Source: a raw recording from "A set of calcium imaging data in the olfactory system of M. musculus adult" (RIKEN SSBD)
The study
The authors use in vivo two-photon GCaMP imaging at several stages of the adult mouse olfactory system (sensory neuron cell bodies, their axon terminals in glomeruli, and mitral/tufted cells) to compare activity during nasal airflow and during odors.

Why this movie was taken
It is one of a series of repeated trials of one olfactory bulb field (anterior4) at airflow rates 50, 100 and 300 (probably mL/min); this is rate 300, trial 3. GCaMP (variant not recorded) reports calcium in mitral/tufted cell dendrites in glomeruli. Both panels show the same 509 x 509 µm field, 1.99 µm per pixel. Left: fluorescence in gray, fixed contrast. Right: dF/F against the mean of 0-9 s (black no change, red +30%, yellow +80%, white +150% or more, blue -25%, cyan -50%). 104 frames, 0.429 s apart, 0.0 to 44.2 s of a 45 s recording. Airflow times are not recorded; onset near 13 s is only inferred from other sampled trials, and the offset is unknown. Frames are 3-frame running means without motion or bleaching correction, so tissue shifts can produce paired red and blue edges. Single sniffs cannot be resolved; fast flicker or banding may be aliasing.

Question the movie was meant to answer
Does calcium in mitral/tufted dendrites change during nasal airflow at this rate, and if so where, when and in which direction?

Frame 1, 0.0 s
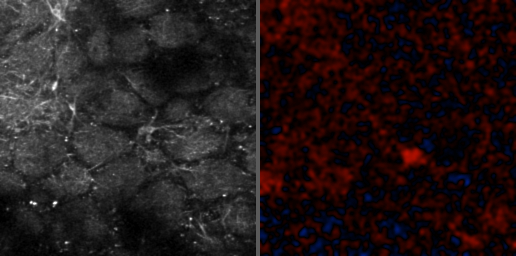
This is the glomerular layer of the olfactory bulb, where each glomerulus collects axons from sensory neurons that express the same odorant receptor. Those axons release glutamate onto the dendritic tufts of mitral and tufted cells, while periglomerular interneurons inhibit both sides of the synapse. GCaMP in the mitral/tufted dendrites outlines the glomeruli as rounded patches of neuropil, many roughly 70-120 µm across. The dark seams between them probably hold unlabelled interneurons, glia and vessels. A few brighter branched cells lie in these seams, their processes running toward neighbouring glomeruli; they may be external tufted cells, but shape alone does not settle this.

In other work, airflow alone evoked responses in sensory axons of about half of all glomeruli, probably because many sensory neurons also respond to mechanical force (PMC13116878). Airflow may also recruit inhibition, so dendritic calcium could rise in some glomeruli and fall in others.

The network is now at baseline, before the inferred airflow onset. The field as a whole sits only about 3% above its mean. Two places stand out: a compact patch of neuropil, about 30 µm wide, just below the central branched cell, raised by about 20%, and more weakly a glomerulus at the left edge, by about 12%. These are probably spontaneous or breathing-linked activity in single glomeruli or tufts.

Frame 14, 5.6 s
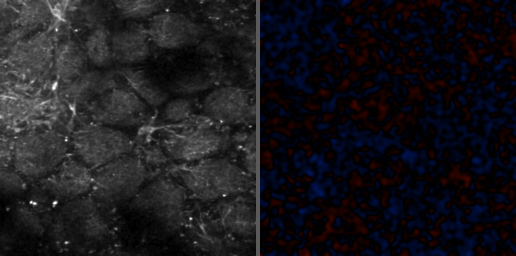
Before the inferred airflow onset, individual glomeruli are fluctuating independently rather than the whole field changing together. The small tuft below the central branched cell stays active to about 0.9 s, is near its mean by 1.7 s, dips modestly below it at 4.7 s and has nearly recovered now. Because the reference is the 0-9 s average, such dips may be pauses between spontaneous bursts rather than active inhibition.

A glomerulus to its lower left is raised as a whole at 0.9 and 3.9 s. In between, at 2.6 s, calcium is raised mainly in a small core and a thin process running along the seam toward the central cell. This suggests one mitral or tufted cell firing alone, with more of its sister cells joining at other times, probably through dendritic coupling and shared glutamate. A glomerulus to the lower right sits below its mean until about 2.6 s, then recovers.

All these changes are small, and now most glomeruli are back near their means. They set the background that any airflow response must exceed.

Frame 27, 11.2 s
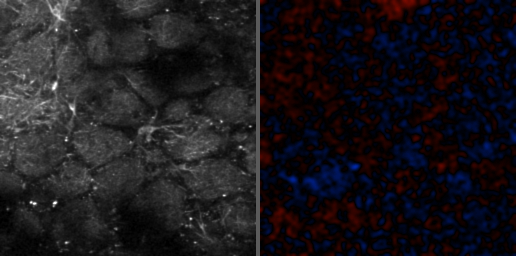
Before the inferred airflow onset, glomeruli continue to switch separately between active and quiet states, with neighbours moving in opposite directions. The glomerulus lower left of the central cell, raised at 0.9 and 3.9 s, falls below its mean as a whole by 6.4 s, stays low through 8.6 s, nearly recovers by 10.3 s and dips again now. The bright processes at its margins dim too, so its mitral/tufted cells probably pause together, through loss of shared excitation, periglomerular inhibition or both. The dip fills the glomerulus without a paired bright edge, which argues against tissue shift.

Meanwhile the lower-right glomerulus builds activity from about 7.3 s, peaks near 9.4-10.3 s and has largely subsided now. The small round glomerulus above it rises weakly at 9.4-10.3 s. Now a glomerulus at the anterior4 field's edge, beyond the upper glomeruli, becomes active. Such slow, second-long events probably reflect spontaneous bursting, so an isolated later change cannot be assigned to airflow by itself.

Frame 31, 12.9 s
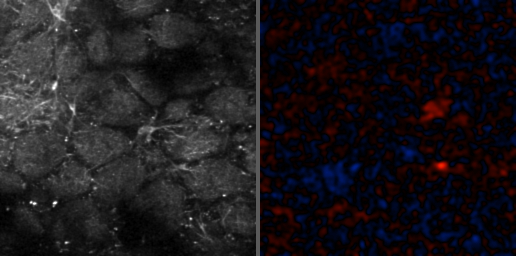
Two separate mitral/tufted compartments are becoming active just before the inferred airflow onset. The small round glomerulus beside the central branched cell starts with a weak oblique band of raised calcium. The rise strengthens and broadens at 12.4-12.9 s to fill much of the glomerulus, so more of its tuft is probably being recruited.

Earlier, from about 11.6 s, a short bright process at the upper margin of the lower-right glomerulus rises and then stays high. The neuropil beside it rises only faintly at 12.0-12.4 s, which suggests one strongly active dendrite or cell more than the whole glomerulus. It has no paired dark edge, though a small focus shift remains possible.

Elsewhere, the edge glomerulus goes quiet by about 12.4 s, the lower-left pause shrinks but persists, and the tuft below the central cell dips. Both rises begin more than a second before 13 s, but they are small, about 10-20%, and three other trials at this rate do not repeat them at this moment. They are therefore probably spontaneous bursts, not a sign that airflow began early.

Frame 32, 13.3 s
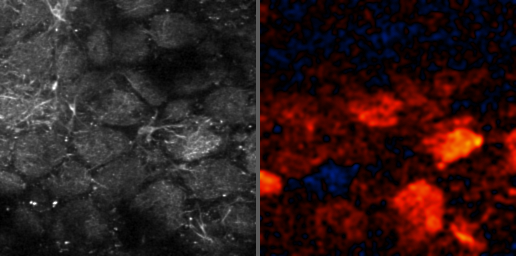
Airflow has probably just reached the nose, because several separate mitral/tufted tufts switch on together in about one frame, unlike the earlier one-at-a-time bursts. Three other trials at this rate and one at rate 50 begin their surge in the same frame from recording start, so the trigger is a timed stimulus and not chance bursting. The glomerulus immediately right of the central branched cell rises most, by about 40-50%. A large glomerulus below that cell, one at the left edge and a fibrous patch at the lower right rise by about 30%; the glomerulus above and left of the cell rises by about 20%. The signal fills glomerular outlines, suggesting shared sensory input to sister cells, amplified by dendritic coupling and glutamate.

The upper field stays flat, but in every trial the response begins at about the same scan line, so this is a mid-frame onset during a top-first scan and says nothing about which glomeruli lead. The lower-left glomerulus is scanned after that line yet stays about 5% below its mean, so its drive is weaker or slower than its neighbours'.

The small round glomerulus beside the central cell merely holds its earlier rise of about 11%, and the short process at 12.9 s persists weakly.

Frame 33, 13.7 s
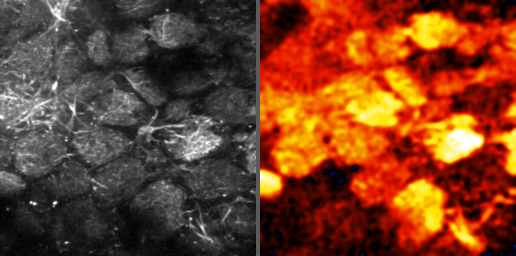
The airflow response now spreads through most of the mitral/tufted network, and calcium rises strongly in one direction. The glomerulus right of the central branched cell reaches about +150% in its core, and that cell and its processes toward it brighten too. The glomerulus above and left of the cell climbs to roughly 80-120%, and many others reach 30-80%. Seams stay in place without paired dark edges, so this is not tissue shift.

The upper glomeruli, flat at 13.3 s, are now clearly active, supporting scan timing over a lack of response. Frame averaging also blurs the true onset order.

Strength still differs between neighbours: the lower-left glomerulus has only returned to near its mean, and several along the lower and right sides barely rise. Broad mechanosensory input probably drives the field, with glomerulus-specific sensitivity and local inhibition setting the gain. The weaker rise between glomeruli may be crossing dendrites or out-of-focus signal.

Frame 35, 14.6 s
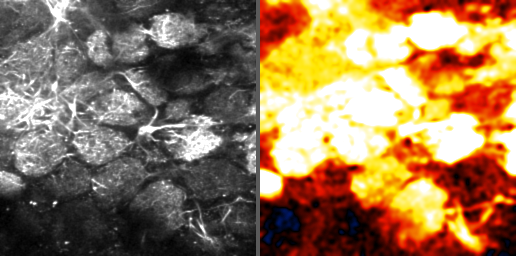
The mitral/tufted network reaches its peak about a second after the surge began, and differences between glomeruli are widening. Frame averaging stretches this climb, so the true rise is probably faster. The glomerulus right of the central branched cell passes the +150% display limit across most of its area by 14.2 s. The upper glomeruli and the left-central cluster largely follow by 14.6 s, so their true peaks can no longer be compared. The central cell and its thick process into that glomerulus rise together, as do the branched cells on the left. This suggests spiking cells with calcium entering throughout their dendrites, not just local synaptic input.

The large lower glomerulus and the fibrous patch beside it started early but now level off near +100%, perhaps because inhibition or receptor adaptation caps them. The lower-left glomerulus rises only to about 20%. The broad lower-right one gains about 15% at 14.2 s and is already falling, so it receives a brief excitation too; such local differences argue against a uniform artifact.

The dim glomeruli at the lower left are likewise excited only briefly, the larger by about 13% until 14.2 s, and a dim corner patch slips just below its mean as activity grows elsewhere. Inhibition or fading sensory drive could turn them so quickly.

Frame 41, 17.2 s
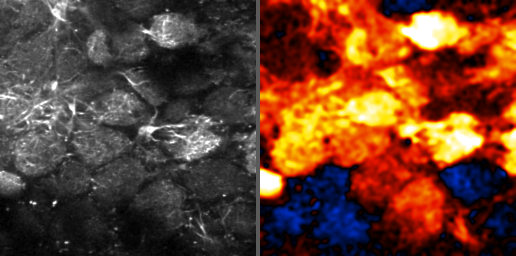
The mitral/tufted network now passes its peak, and the response separates into sustained excitation, fading and suppression. The left-central cluster and large lower glomerulus lose about half their peak by 16.3 s and then decline more slowly, while the upper-left neuropil nears baseline. The glomerulus right of the central cell, the upper-right one and the left-edge one outlast them, with parts still around +150%. Receptor adaptation or growing inhibition could cause the decline; GCaMP decay alone would not readily explain such unequal rates. In a trial at rate 50 almost the whole excitation is gone by about 17 s, so the sustained part probably needs stronger flow.

Meanwhile the broad lower-right glomerulus falls below its mean, in spots from 15.0 s and almost throughout by 16.7 s. The lower-left glomerulus follows from about 15.9 s, and the dim glomeruli at the lower left sink by about 10%. These dips respect glomerular outlines beside still-active neighbours, so bleaching is unlikely. The lower-right and dim lower-left dips recur in every other trial examined, but the lower-left one is absent or slight at this rate, so here its earlier pause may simply be resuming. Periglomerular or lateral inhibition could cause the dips. In other work, however, suppressed mitral/tufted calcium was nearly always matched by less glutamate input (PMC8059884), so reduced sensory drive is as plausible.

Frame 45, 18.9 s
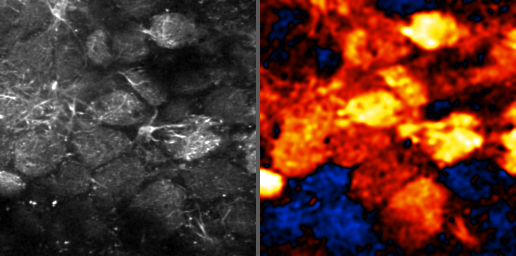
Excitation is now draining from the mitral/tufted network at different rates, while suppression holds and spreads slightly. The round left-central glomerulus stays at about 65% until 18.0 s and then slips to about 50%, while the cluster around it falls more steadily. The upper-right glomerulus drops from about 140% to 100%. The one above and left of the central cell stays near +100% until it begins to fall at 18.9 s, and the left-edge one remains near the display limit. The large lower glomerulus no longer declines, holding at about 35-40%. A shared GCaMP decay after airflow ended would not readily explain this; input probably persists, with receptor adaptation and local inhibition differing between glomeruli.

The lower-left and broad lower-right glomeruli stay about 5-10% below their means even as excited neighbours weaken, so inhibition probably outlasts the peak drive that recruited it, although lost sensory or spontaneous input is also possible. The upper-left neuropil now slips to or just below baseline in patches, and the small round glomerulus beside the central cell dips by 18.9 s. Those dips are shallow, and fading out-of-focus light may be unmasking them.

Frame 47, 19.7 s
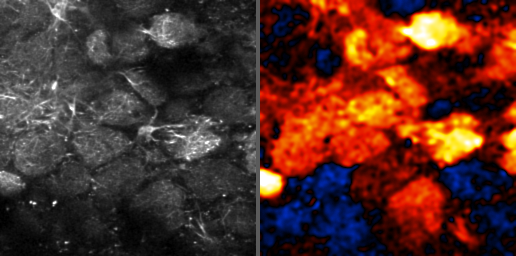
Excitation now shifts between glomeruli of the mitral/tufted network, some losing drive while others gain it. The glomerulus above and left of the central cell, which had held near +100%, falls to about 60% in under a second. The large lower glomerulus drops from about 40% to 30%, so its recent hold was only a pause, and the weakly active neuropil between it and the central cell fades toward baseline.

The central cell loses about a quarter of its rise and the upper lobe of the glomerulus it enters dims alongside, while that glomerulus's far core holds near +110%. This probably reflects differently driven tuft branches, or two adjoining glomeruli. The upper-right glomerulus instead climbs from about 103% to 116%, the small curved one in the upper field gains slightly, and the left-edge one stays strong. Such divergence does not fit a simultaneous loss of airflow.

The dip above and left of the central cell comes within about a second of this time in three other trials at this rate, so it is tied to airflow timing and is not a chance fluctuation. Local adaptation or inhibition may set each glomerulus's course.

The suppressed glomeruli hold below baseline without clear deepening, so weakening neighbours have not yet released them.

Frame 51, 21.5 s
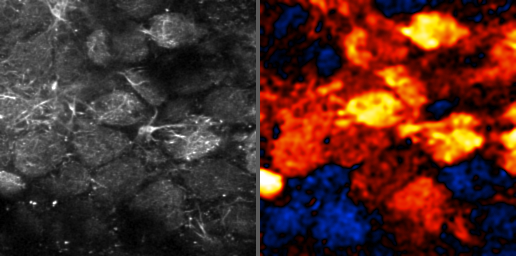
The mitral/tufted network is not simply switching off: some glomeruli are re-excited while others keep fading. The glomerulus above and left of the central cell climbs from about 60% to 80-85% above baseline, mostly by 20.6-21.0 s, and holds there. Its drop at 19.7 s was therefore a temporary dip. The central cell strengthens with it, from about 68% to 82%, and the large lower glomerulus sinks to about 20% by 20.6 s and then regains nearly 30%. GCaMP decay cannot produce such rises, so these cells are firing again.

The glomerulus directly beneath the first falls from about 33% to 20%, the upper-right one from about 116% to 83%, and the core right of the central cell weakens. In three other trials at this rate the same glomeruli rise or fall at nearly the same times, whereas their baseline fluctuations do not match. The waves are therefore locked to airflow, so chance bursting and free breathing are poor explanations. Uneven sensory adaptation, timed inhibition or aliasing of a pulsed airflow could produce them.

Suppression deepens mildly in the dim neuropil below the lower-left glomerulus, from about 20.6 s, so inhibition or lost sensory drive still persists there.

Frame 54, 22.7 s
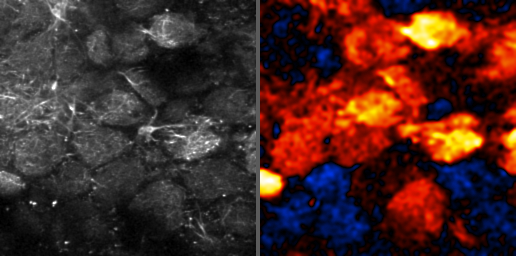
The re-excited glomerulus above and left of the central branched cell is losing its extra drive, falling from about 83% to 60% above baseline. With the dip at 19.7 s, this makes its activity wax and wane over a few seconds. Three other trials at this rate show nearly the same wave, so it probably reflects airflow-locked input or inhibition; aliasing of a pulsed airflow remains possible. The elongated glomerulus above the central cell fades alongside it, from about 50% to 35%.

The upper-right glomerulus does the opposite, regaining strength from about 78% to 90% from 22.3 s after its recent weakening. Excitatory drive therefore persists in parts of the mitral/tufted network, which argues against a simple shared decay.

The weakly active neuropil between the central cell and the large lower glomerulus drains almost to baseline, while that glomerulus peaks at about 30% near 21.9 s and starts down again. Its edge now stands out more sharply, perhaps as diffuse background signal fades. The lower-left glomerulus stays suppressed and dips to about -11%, and the shallow dip in the upper-left neuropil persists, so suppression is neither lifting nor spreading much.

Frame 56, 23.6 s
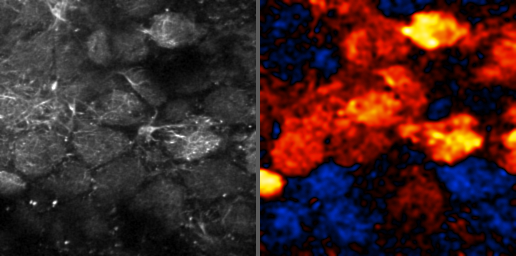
Drive to the large lower glomerulus is now failing: after peaking near 30%, it falls from about 24% to 8% above baseline in under a second, dimming throughout its outline. That is fast enough for its mitral/tufted cells to have nearly stopped firing, with GCaMP decay setting part of the rate. Meanwhile the broad lower-right glomerulus sinks from about -7% to -12% in a more continuous patch, and the neuropil just under the central cell slips slightly below baseline. Shared lateral inhibition could link these changes, but falling sensory input or fading out-of-focus light may also contribute.

The glomerulus above and left of the central cell drops further to about 50%, the one beneath it weakens, and the core right of the central cell loses some strength. The upper-right and left-edge glomeruli stay strong at about 80-90%, though both begin to slip, and the round left-central one briefly regains about 36% at 23.2 s. At this moment the falls are still uneven, so loss of airflow alone does not explain them. The upper-left neuropil stays at or just below baseline.

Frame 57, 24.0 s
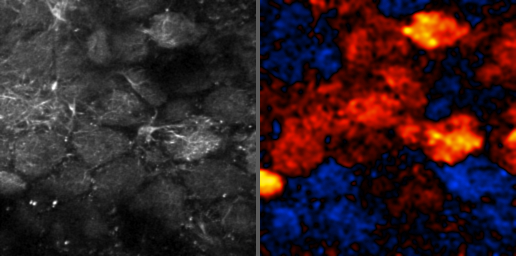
Excitation is now falling across most of the mitral/tufted network at once, unlike the earlier one-glomerulus-at-a-time withdrawal. The glomerulus above and left of the central cell drops from about 48% to 31% above baseline, and the strong upper-right one from about 80% to 50%. The elongated one above the central cell, the curved one in the upper field and the round left-central one all dim in the same frame. The tissue begins to slide by under a micrometre, far too little to dim whole glomeruli.

This shared fall fits a common loss of input, such as the end of airflow. Three other trials at this rate fall at the same time after recording start, so a trough between free breaths is a poor explanation. Frame averaging blurs the exact moment, but the large lower glomerulus started down before the others, so its fall may be its own. The left-edge glomerulus and the core right of the central cell lose proportionally less, perhaps because they retain more drive.

Suppressed glomeruli stay below baseline, and the upper-left dip becomes more continuous, so there is no rebound yet.

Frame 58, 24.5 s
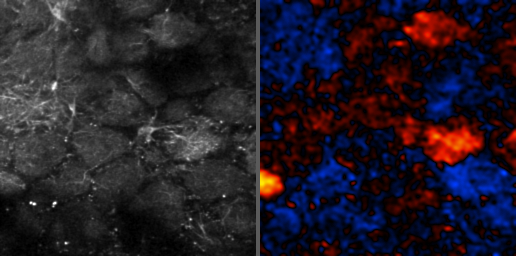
Airflow has probably ended, because the shared fall in mitral/tufted calcium continues and now reaches the glomeruli that had held out. The one above and left of the central branched cell drops from about 31% to 7% above baseline, and the round left-central one from about 19% to 4%. The upper-right glomerulus loses about two-thirds, to nearly 20%, and the core right of the central cell falls to about 35%. A synchronized loss of firing, followed by GCaMP decay, would explain this better than separate adaptation; because averaged frames share data, one abrupt stop can look like several successive falls.

The left-edge glomerulus declines least, to about 55%, and the central cell's process stays weakly raised, so some cells probably keep firing or clear calcium more slowly.

The glomerulus beneath the re-excited one slips just below its mean, and the upper-left dip broadens. The broad lower-right glomerulus stays near -14%, through lingering inhibition or lost sensory and spontaneous drive, although fading out-of-focus light may also unmask such dips. The larger dim glomerulus at the lower left is the first to begin recovering, from about -9% to -5%.

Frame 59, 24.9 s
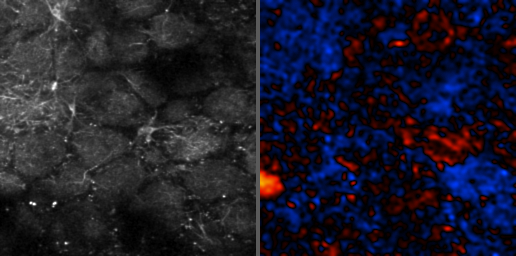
The mitral/tufted network has now lost nearly all its airflow-driven excitation, as expected if common input has stopped and GCaMP is decaying. The core right of the central branched cell falls from about 35% to 10% above baseline in one frame, the upper-right glomerulus drops to a faint, patchy rim, and the glomerulus above and left of the central cell reaches baseline.

What remains in the right-hand glomerulus is streaky, following dendrite-like strands, and the central cell and its process stay about 5% raised. The tissue has slid by about a micrometre during the fall, which edges bright strands, but a rise remains after alignment. Thicker dendrites probably clear calcium more slowly than fine tuft branches, or a few cells still fire. The left-edge glomerulus is the clear exception, still about 40% up.

The broad lower-right glomerulus stays suppressed at about -13% without rebound, whereas the dim lower-left glomeruli have climbed back almost to their means. Shallow dips spread through the dim upper-right neuropil, where lost out-of-focus light could contribute as much as inhibition.

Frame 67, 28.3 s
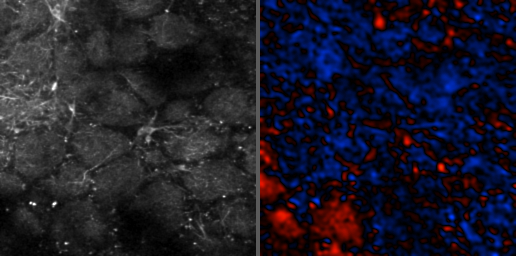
The mitral/tufted network is moving from airflow-driven excitation to a selective after-response. The last streaky activity right of the central branched cell disappears by about 26.2 s, and the left-edge glomerulus falls to roughly 15-20% above baseline, consistent with lost input and GCaMP decay.

The dim glomeruli at the lower left do the opposite. Suppressed during airflow, they cross their means near 25.3 s and reach roughly 10-13% above baseline by 27-28 s, filling rounded outlines; detector offset probably makes the true change larger. Three other trials at this rate show the same rise at the same time, so a chance burst is unlikely. In a trial at rate 50, where excitation had faded long before, a smaller rise follows about the same moment. This favours a response to airflow ending, either in the sensory input or as rebound firing when inhibition lifts. The broad lower-right glomerulus also recovers, but only to near its mean, so release from suppression does not always produce an overshoot.

The branched process of the lower-left glomerulus, active alone at 2.6 s, rises again at 26.2-27.0 s and fades by 28.3 s, probably as one cell bursts. Shallow dips persist elsewhere; lingering inhibition, lost spontaneous drive or bleaching could explain them.

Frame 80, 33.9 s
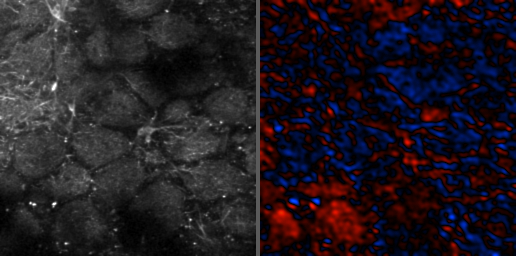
The mitral/tufted network is returning to separate, glomerulus-by-glomerulus activity, with no second shared surge. The broad lower-right glomerulus rises weakly from about 29-30 s, is clearest at 30.9-32.2 s and subsides by 33.0 s, much like its pre-airflow burst. The upper-edge glomerulus, also active before airflow, rises from about 30.9 s, the tuft below the central cell is raised by about 10% at 31.7-32.6 s, and part of the small round glomerulus switches on at 33.0-33.9 s. These probably mark spontaneous bursting resuming as sensory drive and inhibition settle, rather than delayed airflow responses.

The dim lower-left glomeruli instead stay roughly 14-16% above baseline, now for over 6 s. Rebound firing alone would probably be briefer, so sustained excitation or lasting disinhibition fits better. The tissue has slid by almost 2 µm, which leaves streaks with paired dips on bright processes. The after-response survives alignment, though, and appears equally in a trial with little drift, so displacement is not its cause.

The upper-left dip largely recovers by about 32 s, which argues against bleaching there, while the dim upper-right neuropil stays low.

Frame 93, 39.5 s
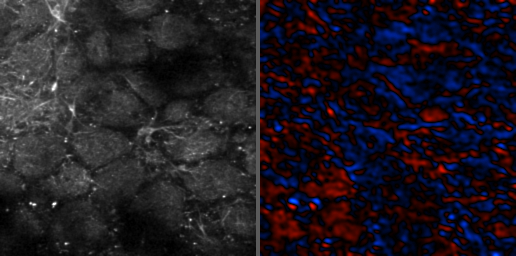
The lower-left glomerulus resumes repeated bursting, like before airflow, so local rhythms are re-emerging in the mitral/tufted network without another shared surge. Calcium is raised only in its lower part at 33.9-34.8 s, fills most of its outline by 35.6-36.9 s at about +17%, shrinks back at 37.8 s and broadens again at 38.6-39.0 s before weakening. Similar whole-glomerulus rises about 3 s apart came before airflow. Sister cells are probably co-recruited through dendritic coupling and shared glutamate, although aliased breathing could contribute. The neuropil just to its right shows no matching dip, so this bursting gives no sign of inhibiting that neighbour.

The dim glomeruli below it slowly decline to roughly 7-8% above baseline, while small displacement edges on nearby bright spots persist and the tissue keeps creeping slowly. Their decline in step fits a waning after-response lasting over 14 s, which other trials at this rate also show.

The tuft below the central cell is briefly active at about 34.3 s. The upper-edge glomerulus largely quiets by 37.8 s, while the small round one stays partly active.

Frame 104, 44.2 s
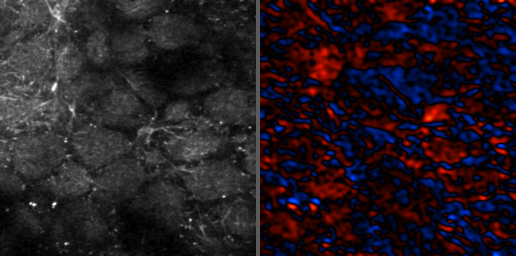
The mitral/tufted network ends the recording in separate local rhythms, with no second shared surge. The lower-left glomerulus fills with calcium again at 40.8-41.2 s, at about +20%, then becomes patchy and weak by 42.1 s. This follows its 39 s rise by only about 2 s, compared with about 2.5 s before that, so the bursting recurs without a fixed period; aliased breathing remains possible.

Other glomeruli keep their own timing. A small one beside the upper-left seam builds from about 40.3 s and is strongest and broadest now, at about +17%. Neuropil beside the upper-left branched cell peaks briefly near 42.5 s, the upper-edge glomerulus becomes active again from 42.1 s, and the small round one stays active and strengthens to a similar level now. The glomerulus right of the central cell only climbs from slightly below its mean to about baseline at the end.

The dim lower-left glomeruli regain about 10% at 42.1-42.5 s before weakening, so their earlier decline was not perfectly steady. Small fluctuations on a waning after-response would fit. The upper-right neuropil stays about 5% low, perhaps through a focus change, bleaching or lost spontaneous drive.

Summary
In each glomerulus, sensory axons excite mitral/tufted tufts while periglomerular interneurons restrain them. GCaMP in the dendrites reports the balance. Until about 13 s, single glomeruli rose and fell separately, probably as spontaneous bursts. At 13.3-13.7 s much of the network switched on within a frame or two, most strongly right of the central branched cell, where calcium passed +150% by 14.2 s. From about 15 s excitation faded unevenly, probably through differing adaptation and inhibition. The broad lower-right and dim lower-left glomeruli, briefly excited at first, fell about 10% below baseline by about 17 s, and so did the lower-left one in this trial. The glomerulus above and left of the central cell dipped at 19.7 s and recovered by 21 s, so input probably continued. From 23.6 to 24.9 s most excited glomeruli fell together, which fits airflow ending. The left-edge glomerulus and streaks right of the central cell outlasted them. Dim lower-left glomeruli then rose from 25.3 s to about +15%, and separate local bursts resumed through 44.2 s.

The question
The movie answers most of it. Calcium rises in most visible glomeruli (13.7 s), while a minority falls below baseline as neighbours stay active (21.5 s). Excitation lasts roughly 10-11 s, from 13.3 s to the shared fall at 23.6-24.9 s (24.5 s), and the large rises are gone by 44.2 s. Three other trials at this rate start and stop in nearly the same frames, so the response follows a timed stimulus and is reliable, although the airflow times themselves were not recorded. In one trial at rate 50 the surge starts in the same frame but is gone by about 17 s, so the sustained part probably depends on flow. Movement stays below a few tenths of a micrometre at the surge. About a micrometre of sliding begins at the fall and grows to about 2 µm, which edges bright strands but is too small to dim or brighten whole glomeruli. Peak sizes are lost above the display limit, small dips may reflect unmasked background, and airflow's mechanical force cannot be separated from traces of odor.

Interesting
First, suppression falls on particular glomeruli. The broad lower-right and dim lower-left ones dip in all four trials at this rate and at rate 50. The lower-left one, which bursts most visibly on its own, dips clearly here but is near or above its mean during airflow in the other three, so spontaneous bursting alone does not predict suppression. The pattern is well supported, its mechanism is not: inhibition is one candidate, and reduced glutamate input, which nearly always accompanied such dips during odors (PMC8059884), is another. Imaging glutamate and calcium together during airflow would separate them.

Second, the dim lower-left glomeruli rise from 25.3 s and stay raised for over 14 s. The rise repeats in all four trials, one with little drift, and a smaller one follows at rate 50 although excitation had ended earlier. An airflow-off response is therefore likely; whether it comes from sensory axons or from released inhibition is open. Varying airflow duration would show whether the rise follows the offset.

Third, several glomeruli wax and wane during airflow (19.7-22.7 s), each with its own timing, and nearly the same waves recur across trials, unlike the baseline bursts. They are therefore tied to airflow rather than to chance or free breathing, although aliasing of a pulsed airflow could mimic them. Faster imaging with recorded airflow, alongside sensory-terminal calcium, could separate input from local circuitry.

